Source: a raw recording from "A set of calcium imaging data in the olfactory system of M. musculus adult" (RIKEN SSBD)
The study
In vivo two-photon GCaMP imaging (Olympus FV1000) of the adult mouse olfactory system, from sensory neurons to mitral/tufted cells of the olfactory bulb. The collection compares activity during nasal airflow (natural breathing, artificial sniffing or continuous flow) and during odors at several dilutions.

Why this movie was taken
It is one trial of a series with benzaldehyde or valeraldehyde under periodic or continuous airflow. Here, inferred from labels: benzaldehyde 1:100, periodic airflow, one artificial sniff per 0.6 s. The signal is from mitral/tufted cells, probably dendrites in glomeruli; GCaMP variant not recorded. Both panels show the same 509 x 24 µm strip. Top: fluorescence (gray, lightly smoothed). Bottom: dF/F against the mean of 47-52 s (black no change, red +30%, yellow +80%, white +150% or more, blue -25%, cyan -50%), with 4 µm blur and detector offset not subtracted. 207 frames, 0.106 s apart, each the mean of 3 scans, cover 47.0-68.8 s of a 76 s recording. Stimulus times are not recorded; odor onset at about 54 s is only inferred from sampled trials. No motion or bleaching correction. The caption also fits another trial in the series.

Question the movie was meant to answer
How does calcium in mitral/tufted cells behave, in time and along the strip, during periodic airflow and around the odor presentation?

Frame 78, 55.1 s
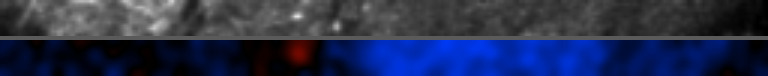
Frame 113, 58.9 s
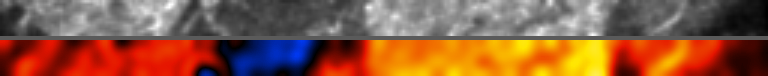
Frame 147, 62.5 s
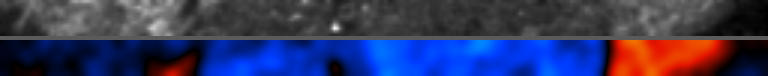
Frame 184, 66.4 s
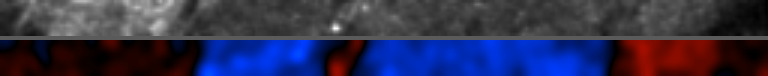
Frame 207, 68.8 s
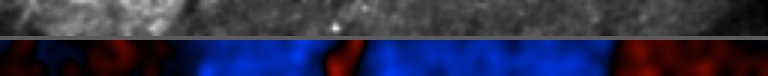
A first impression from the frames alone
Airflow rhythm collapses after odor in both excited and suppressed territories and recovers at different rates. Seen and measured in the notes: after about 61.7 s the airflow modulation falls to about a quarter in the middle-right tufts and also across the gap, where odor had mainly lowered calcium. The middle-right tufts regain nearly their full swing by 68.8 s, while the stretch across the gap reaches about two thirds and still sits below its reference. Inference: activity-dependent fatigue of the excited tufts alone cannot explain silence in the suppressed stretch. Candidates are odor acting on both sets of sensory neurons (including inhibition or block of some), long-lasting wider inhibition, or a change in airflow itself when the odor valve switches.

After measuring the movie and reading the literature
After an odor, the sniff rhythm fades locally
In both benzaldehyde trials, three stretches of the smell centre largely stopped following the air puffs for a few seconds after the odor ended, whether their average calcium had been raised or lowered, while neighbouring spots kept pulsing and another odor left one of these stretches pulsing, so lost airflow is an unlikely cause.

The cause is untested: no flow trace, blank valve trial or sensory-axon signal comes with these movies. What is seen is one field, apparently one animal, with two trials per odor.

Each artificial sniff of clean air raises calcium in the mitral/tufted dendrites of this strip, every 0.6 s. The first reader saw this rhythm collapse after benzaldehyde, where the odor had raised calcium and where it had lowered it, and return at different rates. That is confirmed in 2 of 2 benzaldehyde trials. In the main movie the swing falls to 0.25 of its starting size in the middle stretch, 0.22 in the suppressed stretch and 0.23 at the left, and later regains 0.83, 0.72 and at least 0.84. Short windows before odor stayed within 0.82-1.26. The suppressed stretch takes longer to half recovery in both trials, but it had already lost half its swing during the odor. The end difference is modest, and recovery constants could not be fitted.

Lost airflow is an unlikely cause. In both benzaldehyde trials a narrow edge by the gap exceeds its own starting swing from about 3 s after offset while the suppressed stretch stays low, and the far-right glomerulus pulses strongly just after offset. In 2 of 2 valeraldehyde trials the suppressed stretch gains rhythm, to 1.3-1.6, while the middle is halved. Against this, the far-right glomerulus later loses rhythm too after benzaldehyde, with a shifted timing in the main movie, and its early pulses may ride on residual odor. A smaller change of flow is not excluded.

Fatigue of excited tufts alone is not enough: prior excitation does not predict the loss, and in continuous flow the middle drops after odor although its mean had hardly risen. Broad inhibition from strongly excited glomeruli also fits poorly, as valeraldehyde drives the far-right glomerulus twice as hard without silencing the suppressed stretch. What remains is an effect of the odor-glomerulus pairing. I favour reduced sensory input (about 50%); local inhibition stays open (about 30%). In the suppressed stretch, benzaldehyde under periodic air gave no onset peak above baseline and valeraldehyde did, which speaks against simple adaptation after excitation there.

The nearest paper opened finds that suppressed mitral/tufted calcium often goes with reduced glutamate, but scores only up to 0.5 s after odor. Left as new is the loss and return of the air-driven rhythm, stretch by stretch. The likely source paper was unavailable and may plot these trials. Averaging, blur or excerpting cannot create the loss; low calcium may exaggerate it. Imaging sensory axons through odor offset would decide between nose and bulb.

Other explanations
1. Weaker airflow at the valve switch: about 5% as main cause. Against: within the same trials the edge regains more than its baseline swing from about +3 s (2 of 2 benzaldehyde) while the suppressed stretch is low; right glomerulus at 2.2-2.4x just after offset; suppressed stretch enhanced while middle is halved (2 of 2 valeraldehyde); residual rhythm in middle and suppressed stays within about 45 ms. For: right glomerulus in the main trial later falls too and shifts in time, and several regions are low in the first 1-2 s. Its early pulses may ride on residual odor, so they show that flow continues, not its exact strength. A smaller flow change is not excluded.
2. Bulbar inhibition lasting seconds: about 30%. For: several glomeruli fall together at benzaldehyde offset. Against a broad form: valeraldehyde drives the right glomerulus harder (mean +2.3 to +2.4 against +0.9 to +1.1) with no loss in the suppressed stretch; in movie 57 right is near zero by +2.4 s while suppressed and middle are -0.21 and -0.28. A local, odor-specific form is not excluded.
3. Fatigue of excited tufts alone: about 8%. Against: suppressed stretch; no relation to prior mean. May add in middle and right, which lose rhythm after strong excitation by valeraldehyde.
4. Indicator floor at low calcium: about 6% as whole cause. In the middle, swing at mean -0.22 is alike across odors (0.61-0.70x), so part of the lost swing may be the lowered mean itself; the lowered mean still needs a cause.
5. Drift, bleaching, splicing, averaging: about 1%.
6. Residual odor: likely contributor, since the right glomerulus keeps responding after offset.

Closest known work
Nearest: PMC8059884 (opened passages): glutamate and calcium in the same mitral/tufted glomeruli; suppressive calcium often accompanied by reduced glutamate, attributed to sensory adaptation, receptor-level inhibition or loss of external tufted drive. Same: glomerulus- and odor-specific suppression below baseline. Left as new: suppression there was scored only up to 0.5 s after odor, and the passages read do not follow the air-driven rhythm through its loss and return.
PMC4585128 (opened passages): 30 s of odor reduces later responses to it for minutes, of peripheral origin. Differs: tests odor responses, not the airflow response.
PMC7335155 (opened passages): odor antagonism in sensory neurons, with some inhibitory responses. Differs: mixtures.
PMC8474650 (opened passages): bulb output adapts while input is stable; supports the bulbar rival.
PMC3578271 (opened passages): inhibited juxtaglomerular cells and glomeruli, often recovering rapidly at offset, argued to be postsynaptic. Here suppression deepens at offset.
PMC6597857 (opened passages): artificial inhalation; transients just after odor ascribed to incomplete clearance, as in the right glomerulus here.
PMC13116878 (opened passages): basal glomerular activity depends on airflow and varies by glomerulus.
PMC7378796 (opened passages) and PMC3610170 (opened passages): sniff-locked mitral/tufted calcium; no post-odor rhythm loss in the passages read.

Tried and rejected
Global airflow loss as sole cause: unlikely, from edge, right and valeraldehyde comparisons. Prior mean excitation as predictor: no relation. Suppression following the right glomerulus's after-response: not supported by movie 57. Weak excitation at onset in the suppressed stretch: not seen in the 2 periodic benzaldehyde trials, seen in continuous flow. Drift, saturation, duplicated frames: negligible. Excerpting and averaging: each frame averages 3 scans (0.106 s), which lowers a 0.6 s rhythm equally before and after; the excerpt ends at 68.8 s of 76 s, so full recovery is not seen; blur and color coding do not matter, since the gray panel and dF/F panel agree. Exponential recovery constants: hit bounds, not used. Offset in movie 63 first set at 60.33 s, later 60.5 s. Ten literature searches found no report of air-driven rhythm loss and return per glomerulus after odor.

